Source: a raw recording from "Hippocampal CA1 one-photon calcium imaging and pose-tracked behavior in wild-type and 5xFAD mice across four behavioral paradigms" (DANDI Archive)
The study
A data collection for asking how hippocampal CA1 cells represent place, movement, objects and context across days, genotypes and treatments. In this paradigm, mice explore a round 98 cm arena for 12 min on three days; saline or the NMDA-receptor blocker MK-801 is injected only before day 2.

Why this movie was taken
It is one of many recordings, not chosen for what it shows. Mouse F06, 5xFAD (amyloid model of Alzheimer's disease), male, 12 months, is freely moving on day 1, uninjected that day. GCaMP6s (AAV, CAG promoter) brightens as calcium rises in active neurons; a head-mounted miniscope images dorsal CA1 through a GRIN lens. Left: fluorescence. Right: local dF/F above each pixel's 30th percentile, diffuse background removed, black 0 to white +128.4%; field-wide changes show only on the left. 2.42 µm per pixel; 178 frames, 0 to 59.43 s, starting 657 s into the session. Ten raw frames are averaged per frame (about 0.34 s), so fast changes are blurred; single-plane widefield, motion-corrected by the authors, lossy compression, no bleaching correction. Scored rearing: 7.0-8.2, 12.2-12.8, 17.3-17.8, 22.6-23.1, 43.2-45.9 s; centre zone from 16.1 s. Mean speed is 2-14 cm/s before 20 s, 1-6 after.

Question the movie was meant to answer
Which CA1 cells are active, when, and does their activity relate to the mouse's position, speed or rearing?

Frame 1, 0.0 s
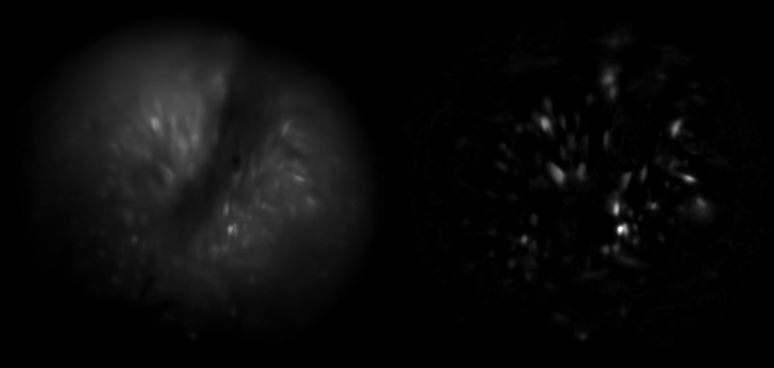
Pyramidal neurons of dorsal CA1 are being filmed through a GRIN lens while the mouse explores the arena. Each receives input from CA3 and entorhinal cortex, is restrained by local interneurons, and typically stays silent until the animal enters its place field, when bursts of spikes let calcium in and GCaMP6s brightens. The indicator decays over about a second or more, so a glow reports recent firing. CAG is not cell-type specific, so some of the labelled cells could be interneurons. In other 5xFAD work, amyloid is linked to hyperactive neurons and unstable place codes; one mouse without a control cannot test that here. The recording asks whether particular cells follow position, speed or rearing.

At this moment CA1 shows sparse, distributed activity: a few dozen somata stand above their own low level, most of them weakly. The strongest is a tight pair beside the dark band, with another active cell close by along the same flank. The band is about 100 µm across: perhaps a large blood vessel absorbing light, here called the vessel, though an unlabelled fold or gap is possible. Moderately active cells lie on both sides of it, with many dim neighbours between them. Their elongated outlines could be tilted somata with proximal dendrites or off-axis lens blur. The mouse is in its faster-moving period, not rearing, but one frame cannot tie any cell to behaviour.

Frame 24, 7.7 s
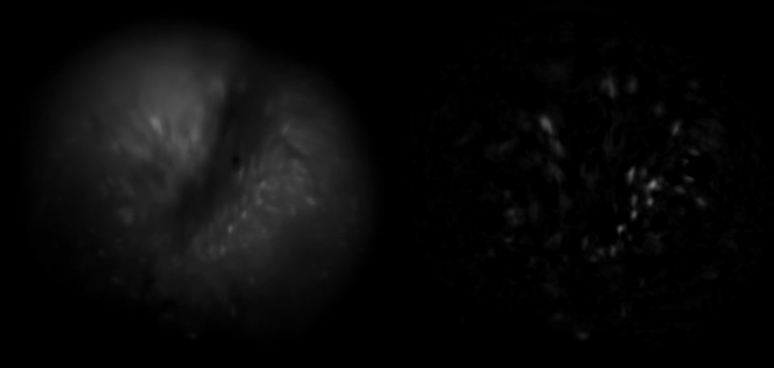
Activity in CA1 has passed from one small set of cells to another, as expected if the mouse's movement drives successive ensembles, and has thinned overall. The pair that was strongest beside the vessel fades over several seconds. Between 1.3 and 2.7 s, two neighbours farther along the same flank and a small group beyond the pair switch on almost together. By 4.0 s other cells join on both sides of the vessel, including one next to the bright elongated cell across it.

Each fast onset is followed by a slow fade, which fits a burst of spikes and then calcium clearance and GCaMP6s unbinding, perhaps prolonged by further firing. Most cells are already dimming by 6.4 s, before rearing starts at 7.0 s, so rearing did not start the decline. A few cells set back from the vessel flank strengthen by 7.7 s, during rearing, but some were rising at 6.4 s. Place, speed or chance co-firing could each explain these shifts; one pass cannot separate them.

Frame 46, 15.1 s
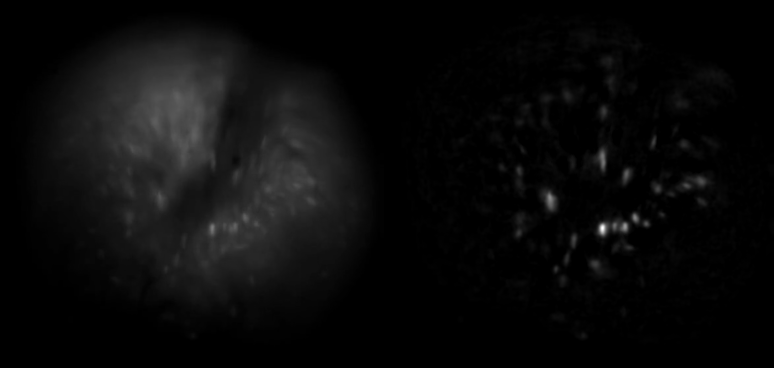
CA1 keeps handing activity from one small set of cells to another, mostly without a regular direction across the tissue. A cluster on the vessel flank, already active at 7.7 s, peaks near 9.1 s and then fades. Across the vessel, one cell peaks near 10.1 s and its neighbour at 11.4 s. A lone cell near the vessel's lower end switches on by 10.1 s and dims over about five seconds, consistent with a burst followed by slow GCaMP6s decay. Another cell across the vessel builds from 12.8 to 15.1 s, suggesting repeated firing. By 15.1 s a short row on the near flank is strongest, just before the mouse enters the centre zone at 16.1 s.

A streak at the vessel edge appears by 12.8 s, around the 12.2-12.8 s rear, and outlasts it. It could be a neuron or its process, but the dark band's outline also changes, so vessel dilation or tissue shift may contribute. The successive ensembles fit place coding, but speed or chance remain possible.

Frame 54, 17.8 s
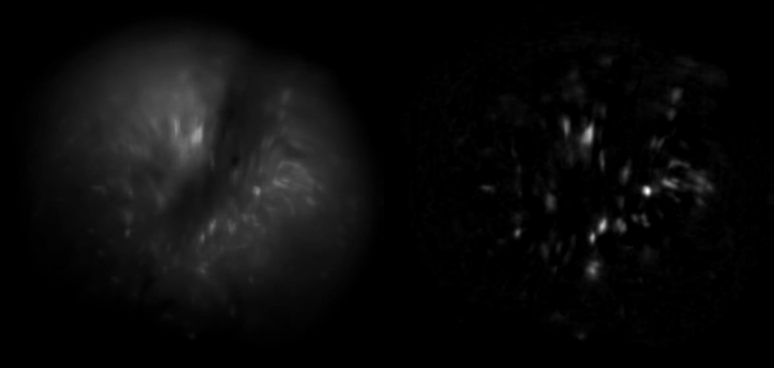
CA1 recruits a new ensemble on both sides of the vessel as the mouse enters the centre and then rears. The row on the near flank fades unevenly, its brightest member holding until 16.8 s, probably through continued firing. The cell across the vessel that had been building, and the vessel-edge streak, also decline gradually. The streak's decay favours a calcium transient in a neuron or process, though tissue shift is not excluded.

A cell just below the row joins by 16.1 s, and a fan of elongated cells farther along this flank strengthens from 16.8 s. Between 16.8 and 17.5 s, a compact cell beside the fan switches on sharply, and two cells across the vessel brighten together.

All of these last onsets are already under way at 16.8 s, though one of the pair only faintly, and the rear begins at 17.3 s, so rearing cannot have started them. Position in the centre, slowing or preparation to rear could contribute; whether the same cells return at the next rear would help separate these.

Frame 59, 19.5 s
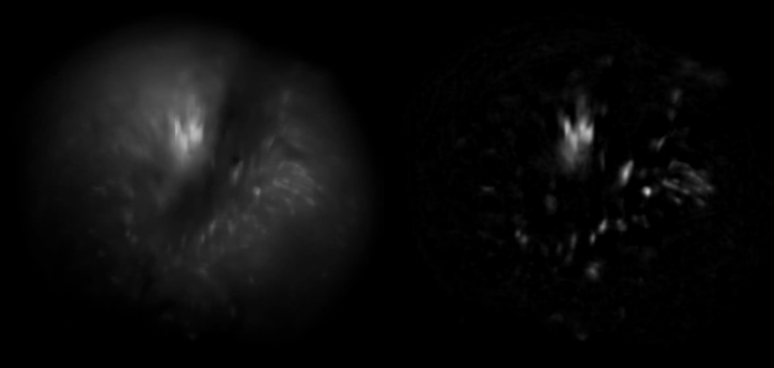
CA1 activity now concentrates in a tight group across the vessel, built around the two cells that brightened near the last rear. One of them dims slightly until about 18.5 s, while the other brightens without pause. From 18.8 s the cells between and beside them switch on, and by 19.5 s the whole group is at its strongest so far. The haze around it probably combines out-of-focus somata, dendrites and scattered light, so the number of firing neurons is uncertain. Shared input could recruit these neighbours together, although in other mice nearby CA1 cells have unrelated place fields (PMC12933062).

On the near flank, an elongated cell by the vessel climbs from 18.8 s, probably through repeated firing. The compact cell and the row fade slowly, consistent with calcium clearance, while the fan dims only slightly.

This surge steepens about a second after rearing ended at 17.8 s, too late to be only GCaMP6s lag. One founding cell has also been rising since 16.8 s, before that rear, so rearing is an unlikely trigger. Position in the centre or slowing remains possible.

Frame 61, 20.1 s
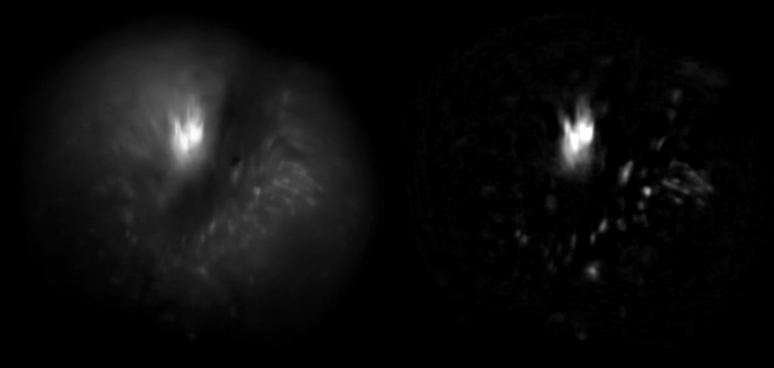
The tight group across the vessel keeps firing hard: calcium is still entering faster than it is cleared, and GCaMP6s brightens at each step to 20.1 s. The cell nearest the vessel leads at 19.8 s, then its neighbours catch up. The raw fluorescence rises too, so background removal did not create the surge. The brightest somata now reach the top of the dF/F scale, hiding any further rise there. The surrounding haze grows with them but does not spread across CA1, which fits scattered light from a few strongly bursting cells better than a travelling wave. Hyperactive clusters are described near plaques in other amyloid mice, but no plaques are imaged here.

Elsewhere activity mostly subsides: the elongated cell by the vessel now dims, suggesting its firing has eased, and the row and fan fade. A small cell below the compact one switches on at 20.1 s. With no rear under way, place or slowing remain candidates.

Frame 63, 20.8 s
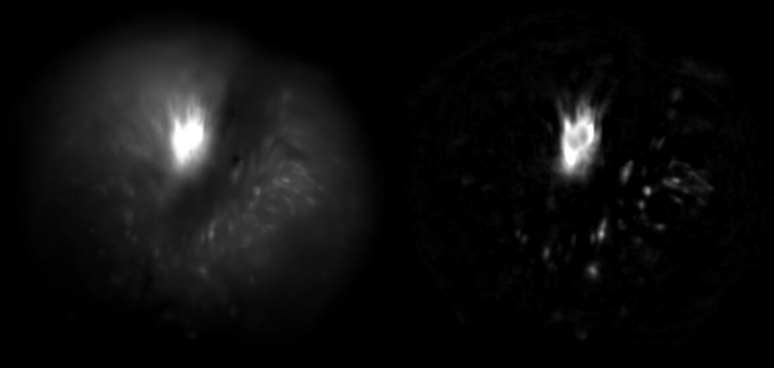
The tight group across the vessel is still gaining calcium, so its neurons have probably kept firing rather than ending with one burst. Raw fluorescence climbs through 20.5 and 20.8 s, and the strongly bright area extends along the group's lower side. The hollow centre in dF/F at 20.8 s does not show that those cells fell silent: raw signal there looks saturated, while the subtracted background probably keeps rising.

This sustained local build-up makes a slow calcium wave harder to dismiss than I suggested earlier. Such micro-waves are reported in other hippocampi expressing viral GCaMP, and amyloid-related hyperexcitability is another candidate, but scattered light could also enlarge the bright area.

The rest of CA1 continues its own sparse exchange: an elongated cell in the near-flank row brightens over both steps, and a small cell below the fan appears by 20.8 s, while most of the fan dims. The surge is therefore not recruiting the whole field. No rear is under way.

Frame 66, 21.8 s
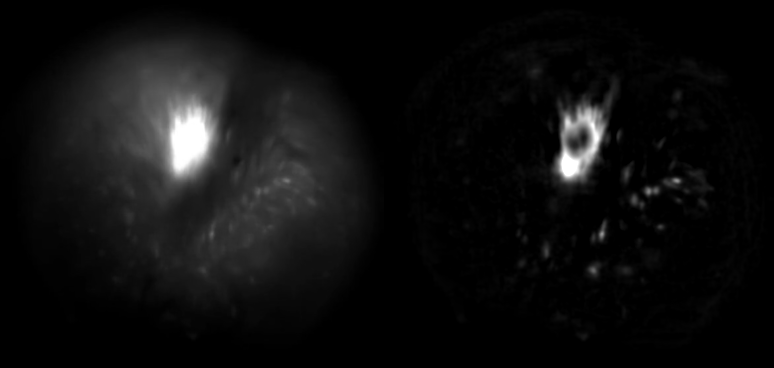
The surge across the vessel is still spreading through neighbouring tissue. Raw fluorescence changes little at 21.2 s, then its saturated area widens by 21.5 and 21.8 s, mainly downward and toward the vessel. The lower edge is now the strongest part in dF/F, having advanced roughly 20 µm in a second, while the hollow deepens where clipped raw signal meets a rising background. Stepwise recruitment of adjacent cells, as in a slow calcium wave, now looks more likely than brief place-field bursts. Scattered light from a few very bright cells could still mimic part of this advance.

A thin streak along the group's vessel side strengthens from 21.5 s, probably a process or tilted cell being drawn in.

Beyond the vessel, ordinary sparse firing continues: two small cells beside the compact one switch on at 21.8 s, while the elongated vessel-side cell fades. The surge has outlasted the last rear by four seconds and the next has not begun, so rearing does not explain its growth.

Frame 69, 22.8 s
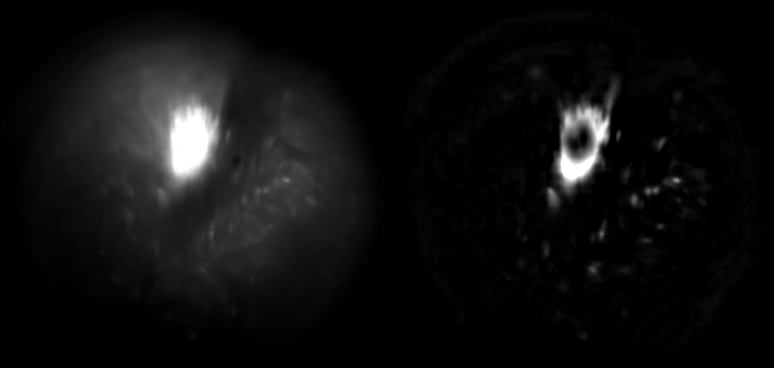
The surge across the vessel is now drawing in separate neighbouring tissue, which strengthens the case for a slow calcium wave. Its lower margin barely moves downward, but by 22.5 s the very bright part extends along that margin toward the vessel, and the vessel-side edge intensifies by 22.8 s. Beyond the margin, an elongated cell or small cluster, barely visible at 22.2 s, rises clearly at 22.5 and 22.8 s and appears in raw fluorescence too. Smooth scattered light would not readily pick out this distinct structure, so calcium is probably rising there, though chance firing remains possible.

Across the vessel, CA1 stays sparse: a small cell at the lower flank appears by 22.5 s and a tilted one brightens at 22.8 s, while the compact cell and its neighbours hold or fade slightly.

The mouse begins rearing at 22.6 s, after recruitment started. The fan and compact cell have not strengthened again, but only 0.2 s of this rear has elapsed; saturation hides the original pair.

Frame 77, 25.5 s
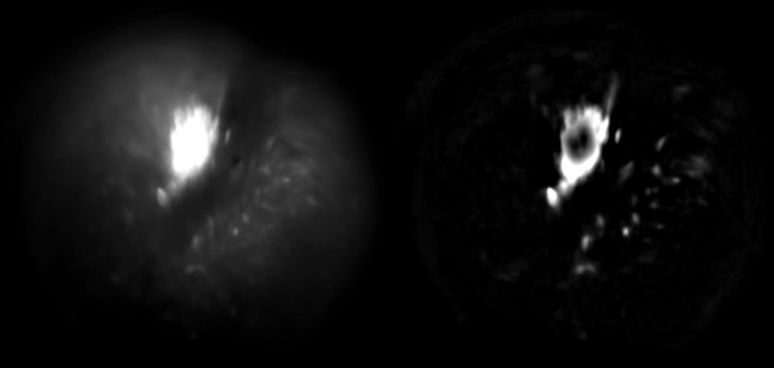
The surge across the vessel reaches its peak and keeps extending toward the vessel's lower end, but not as one smooth front. The separate structure beyond its margin climbs steeply by 23.8 s and nears the top of the scale by 24.5 s; only then does the tissue between fill in, joining the two by 25.2 s. Cells recruited at different thresholds by a slow wave could produce this order, as could shared input or processes linking the two sites. Meanwhile the core is already easing: its saturated raw area is largest at 23.8-24.2 s, about 110 µm across, and has lost some 15% by 25.5 s.

On the near flank, sparse turnover continues. The tilted cell peaks around 23.2-23.8 s, then fades; a small cell beside the surge and a few lower-flank cells build up, and a compact one switches on sharply between 24.5 and 25.2 s.

The rear ended at 23.1 s without a clear return of the previous rear's ensemble, which weakens a simple rearing code. Only the tilted cell fits: it also brightened around the rear at 17.3 s, but it stayed quiet in the two before that, so this may be chance.

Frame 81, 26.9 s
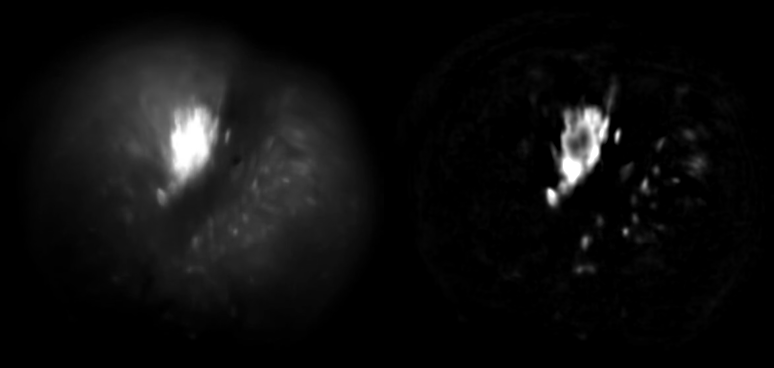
The surge across the vessel has passed its peak: calcium is now being cleared faster than it enters across much of the group, although the core is still saturated in raw fluorescence. That saturated area shrinks and its edges break into streaks, while the bright dF/F rim thins and resolves into separate patches. The hollow fills in as raw signal falls, so this is not renewed firing; it supports the earlier reading that clipping and background subtraction made the hollow. The gradual decline suggests waning firing plus slow GCaMP6s decay.

The late-recruited structure toward the vessel's lower end stays bright while the bridge to it dims, consistent with its later onset. A sliver on the group's far side emerges by 26.2 s, either newly active or unmasked as the glow recedes.

On the near flank, an elongated cell switches on at 26.5-26.9 s, while the compact cell fades. Sparse firing therefore continues after the surge's peak. No rear coincides with the turn.

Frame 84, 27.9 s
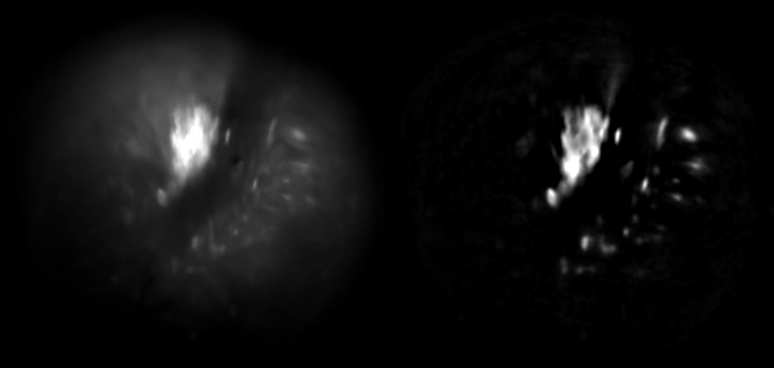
CA1 recruits a fresh ensemble on the near flank while the surge across the vessel keeps subsiding. Near the fan, a rounded cell and an elongated one climb together from 27.2 s, and both are clear in raw fluorescence by 27.9 s. The elongated one begins as a faint short segment and then brightens along its length, so it may be a tilted cell with its dendrite, or two overlapping cells. A neighbour below them joins from 27.5 s, as do a few lower-flank cells between 27.2 and 27.5 s. Rising over successive frames suggests repeated firing rather than a single burst.

No front links these cells to the surge and the tissue between stays dark, so the wave has probably not crossed the vessel. With no rear since 23.1 s, position or shared input are better candidates.

In the surge, the saturated core shrinks further and the hollow fills, exposing streaks that could be individual cells or processes. The late-recruited structure dims only slightly, while its lower neighbour in the group remains brightest.

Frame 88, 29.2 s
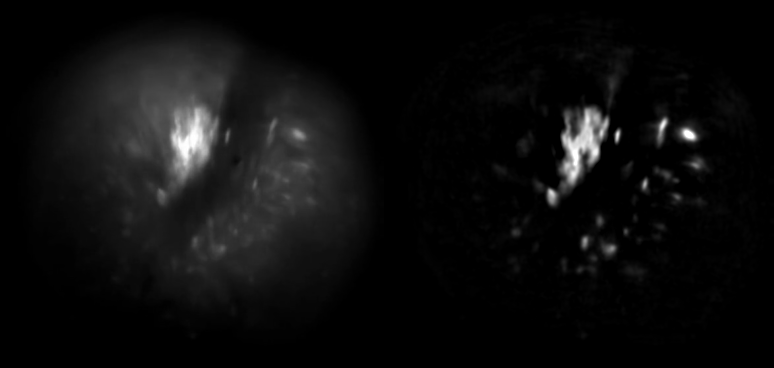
CA1 switches on a scatter of cells while the surge keeps draining. Between 28.5 and 28.9 s, a cell on the lower near flank and a short arc below the fan switch on, a neighbouring lower-flank cell strengthens, and several faint cells appear across the vessel, around its lower end. Most persist at 29.2 s. They lie on both sides with no front between them, so the wave is not reaching them. The number of onsets is no greater than these cells would produce by firing independently, so no shared trigger is needed. Shared input such as a sharp-wave ripple cannot be excluded, since this frame rate could not detect one, and a small focus shift could also reveal several cells at once.

Near the fan, the rounded cell climbs steadily, suggesting continued firing, and the elongated one brightens mostly at one end, perhaps its soma.

The surge's lower part dims fastest, and its raw core resolves into streaks as calcium is cleared. The late-recruited structure fades only slightly. No rear is under way.

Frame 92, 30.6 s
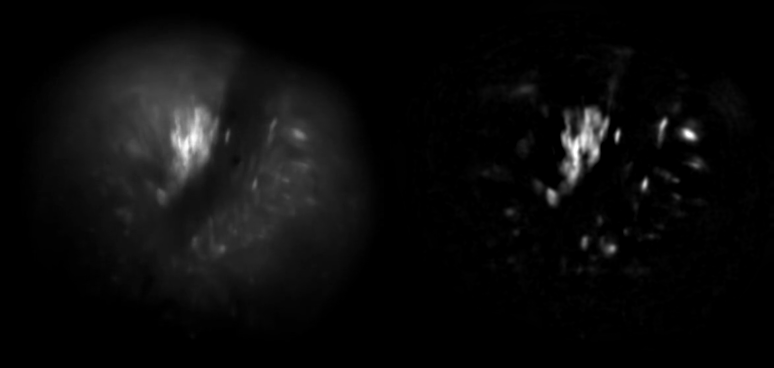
CA1 is mostly quieting after the scattered onsets at 28.5-28.9 s. The arc below the fan and several lower-flank cells fade gradually but unevenly to 30.6 s, which suggests brief firing followed by GCaMP6s decay. A simple return of focus is less likely, because the elongated cell and the small cell beside the surge stay nearly steady. The rounded cell near the fan also stays bright, so it is probably still firing. A small cell on the near flank dims slightly, then brightens at 30.6 s, probably with a new burst.

The surge drains slowly, its dF/F dimming into separate strands while its outline barely changes. Over six seconds past its peak it is still bright, longer than one burst's indicator decay would allow, so residual firing or slow calcium clearance probably sustains it. A faint, diffuse patch beyond its upper end appears by 29.9 s; it could be out-of-focus activity or signal unmasked as the glow recedes. No rear is under way.

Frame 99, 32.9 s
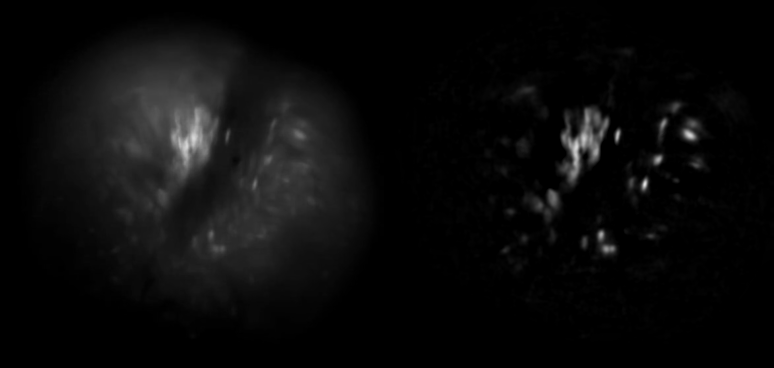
CA1 is recruiting again on both sides of the vessel while the surge continues its slow decline. The late-recruited structure now dims noticeably and its bridge to the surge nearly disappears, but tissue next to it activates in turn: a faint cell below from 31.2 s, then a broader patch on the side away from the vessel by 32.2 s, with weaker cells farther out. A weakened slow wave could still be creeping outward here. However, the near flank turns on over the same period, so shared input or chance overlap is equally plausible.

There, a neighbour of the small bright cell and a diffuse cell above the elongated one appear by 31.2 s. Between 32.2 and 32.9 s, a cell between them and one on the lower flank switch on sharply, as expected from bursts, and another brightens beside the rounded cell, which itself fades slightly. These staggered onsets fit ordinary turnover better than one synchronous event. No rear is under way, so rearing cannot explain them.

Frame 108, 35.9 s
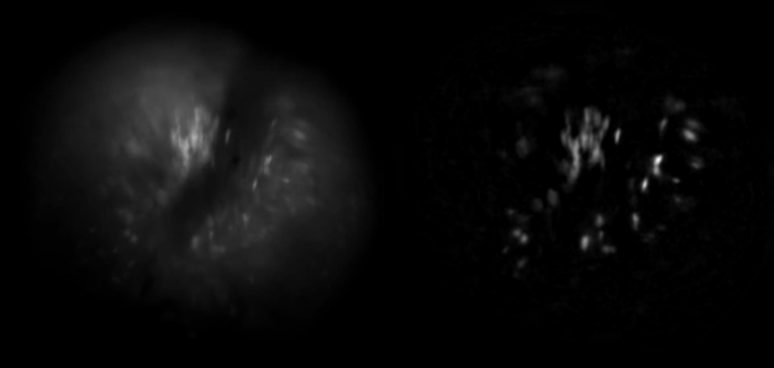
CA1 passes activity to new cells on both sides of the vessel while the surge keeps fading. On the near flank, the cell that switched on at 32.9 s climbs to the top of the dF/F scale by 33.9 s, and a part just below it then brightens: an adjoining cell, or its own dendrite. The pair stays bright to 35.9 s, longer than one burst would explain, so firing probably continues. A cell farther down the flank rises between 33.6 and 34.2 s, and two lower-flank cells follow at 35.6 s as their earlier neighbours fade.

Across the vessel, several compact cells beyond the late-recruited structure strengthen by 33.6-33.9 s while that structure and the patch beside it dim. This order could fit outward creep, but the cells are discrete, no front is visible, and the near flank activates at the same time. Shared input or ordinary turnover is therefore more likely than the weakened wave I suggested. The rounded cell near the fan declines gradually, consistent with calcium clearance. No rear is under way.

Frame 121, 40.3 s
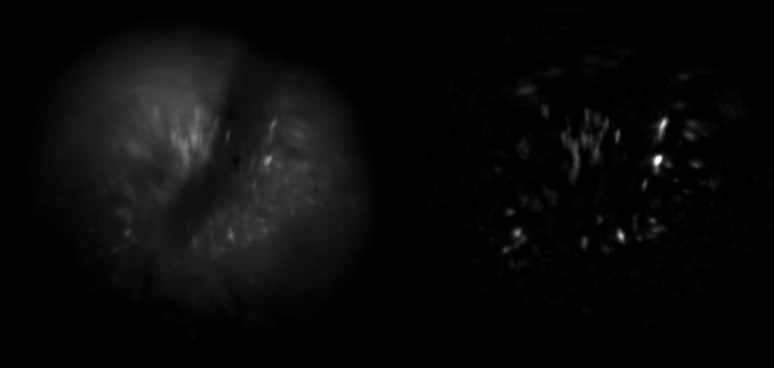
CA1 quiets until about 37.3 s, then recruits cells in two close steps. By 38.3 s several small lower-flank cells and a cell across the vessel's lower end switch on, along with a faint streak beyond the surge's upper end. At 38.9 s the upper member of the near-flank pair fires again, returning to the top of the dF/F scale, and the elongated cell above it brightens sharply, mainly at one end, probably its soma. Both stay bright to 40.3 s, so firing probably continues, while the first group mostly fades.

The pair's lower member does not brighten with its partner, so it is more likely an adjoining cell than the dendrite I allowed for earlier.

The first step is scattered across both sides, but its onsets are no denser than independent firing would give, so ordinary turnover explains it as well as shared input or place would. The next rear is almost three seconds away at 40.3 s. The surge keeps draining evenly, with no new outward recruitment from its edge, consistent with slow calcium clearance.

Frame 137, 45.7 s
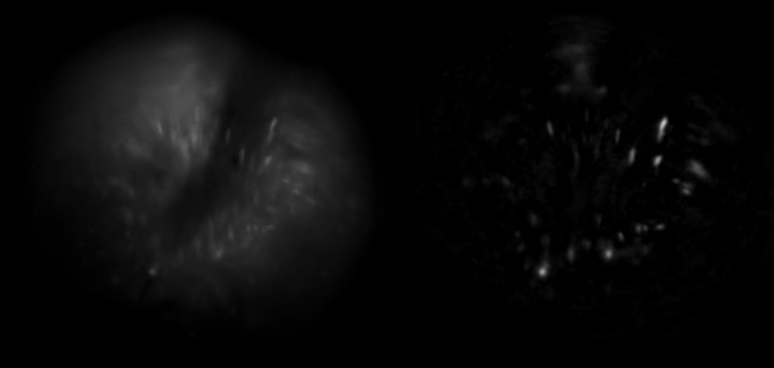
CA1 hands activity to new cells one after another, and some of the onsets fall within the longest rear (43.2-45.9 s). Two neighbours on the near flank switch on by 42.0 s. By 42.3 s the elongated cell brightens again along its length, and a streak follows beyond the surge's far side, so these began about a second before the rear. Between 43.7 and 44.3 s, about half a second into it, a dozen or more cells start to brighten after a short lull, including one at the vessel's near edge and a hazy lower-flank cell. Most are faint: counted together they are more than chance would give, but the stronger ones alone are not. A response to rearing, a posture-related focus change or coincidence could explain them. One cell by the vessel's lower end climbs later, by 45.7 s.

The upper pair member fades gradually, consistent with calcium clearance, and the surge is almost gone.

Beyond the surge's upper end, at the edge of the lens view, a diffuse patch grows from 44.0 s, and raw fluorescence there rises by more than half by 45.7 s. Such a rise is too large for blood volume alone, and the field shows no sideways shift, so out-of-focus firing or a new slow calcium event is more likely.

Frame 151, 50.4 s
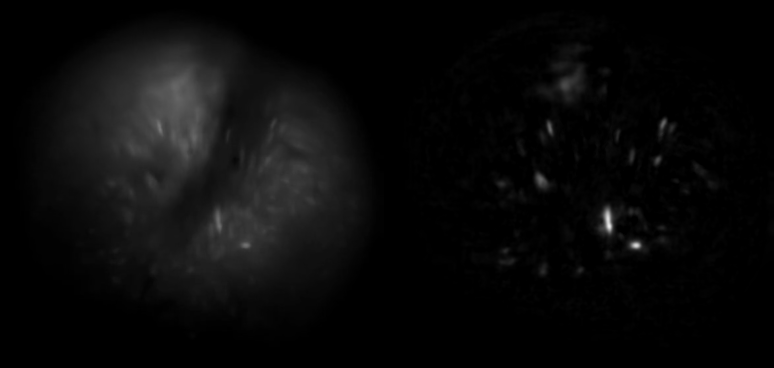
CA1 hands activity to a new set of cells as the mouse comes down from its long rear. By 46.3 s, 0.4 s after the rear ends, a compact cell on the lower near flank and a broader wedge-shaped cell across the vessel start to brighten, and both climb steeply by 47.3 s. The compact cell stays near the top of the scale until about 48.7 s, suggesting continued firing, while the wedge fades from 48.0 s. Resuming movement, a new position or indicator lag from firing late in the rear could each explain this pair. By 47.3 s raw fluorescence also rises by about 8% across the outer field, so a broad neuropil or focus change coincides with these onsets.

Other cells follow separately: an elongated cell across the vessel and a fainter neighbour brighten by 48.7 s, and one at the vessel's near edge, barely visible at 49.7 s, fires strongly by 50.4 s. The cells active during the rear mostly fade, consistent with calcium clearance.

The diffuse patch travels: by 46.3 s its leading edge has advanced about 40 µm toward the surge's former site in under two seconds, a pace like the surge's own. It outlasts the rear by over four seconds. A slow calcium event now fits better than stationary out-of-focus firing or posture-linked tissue shift.

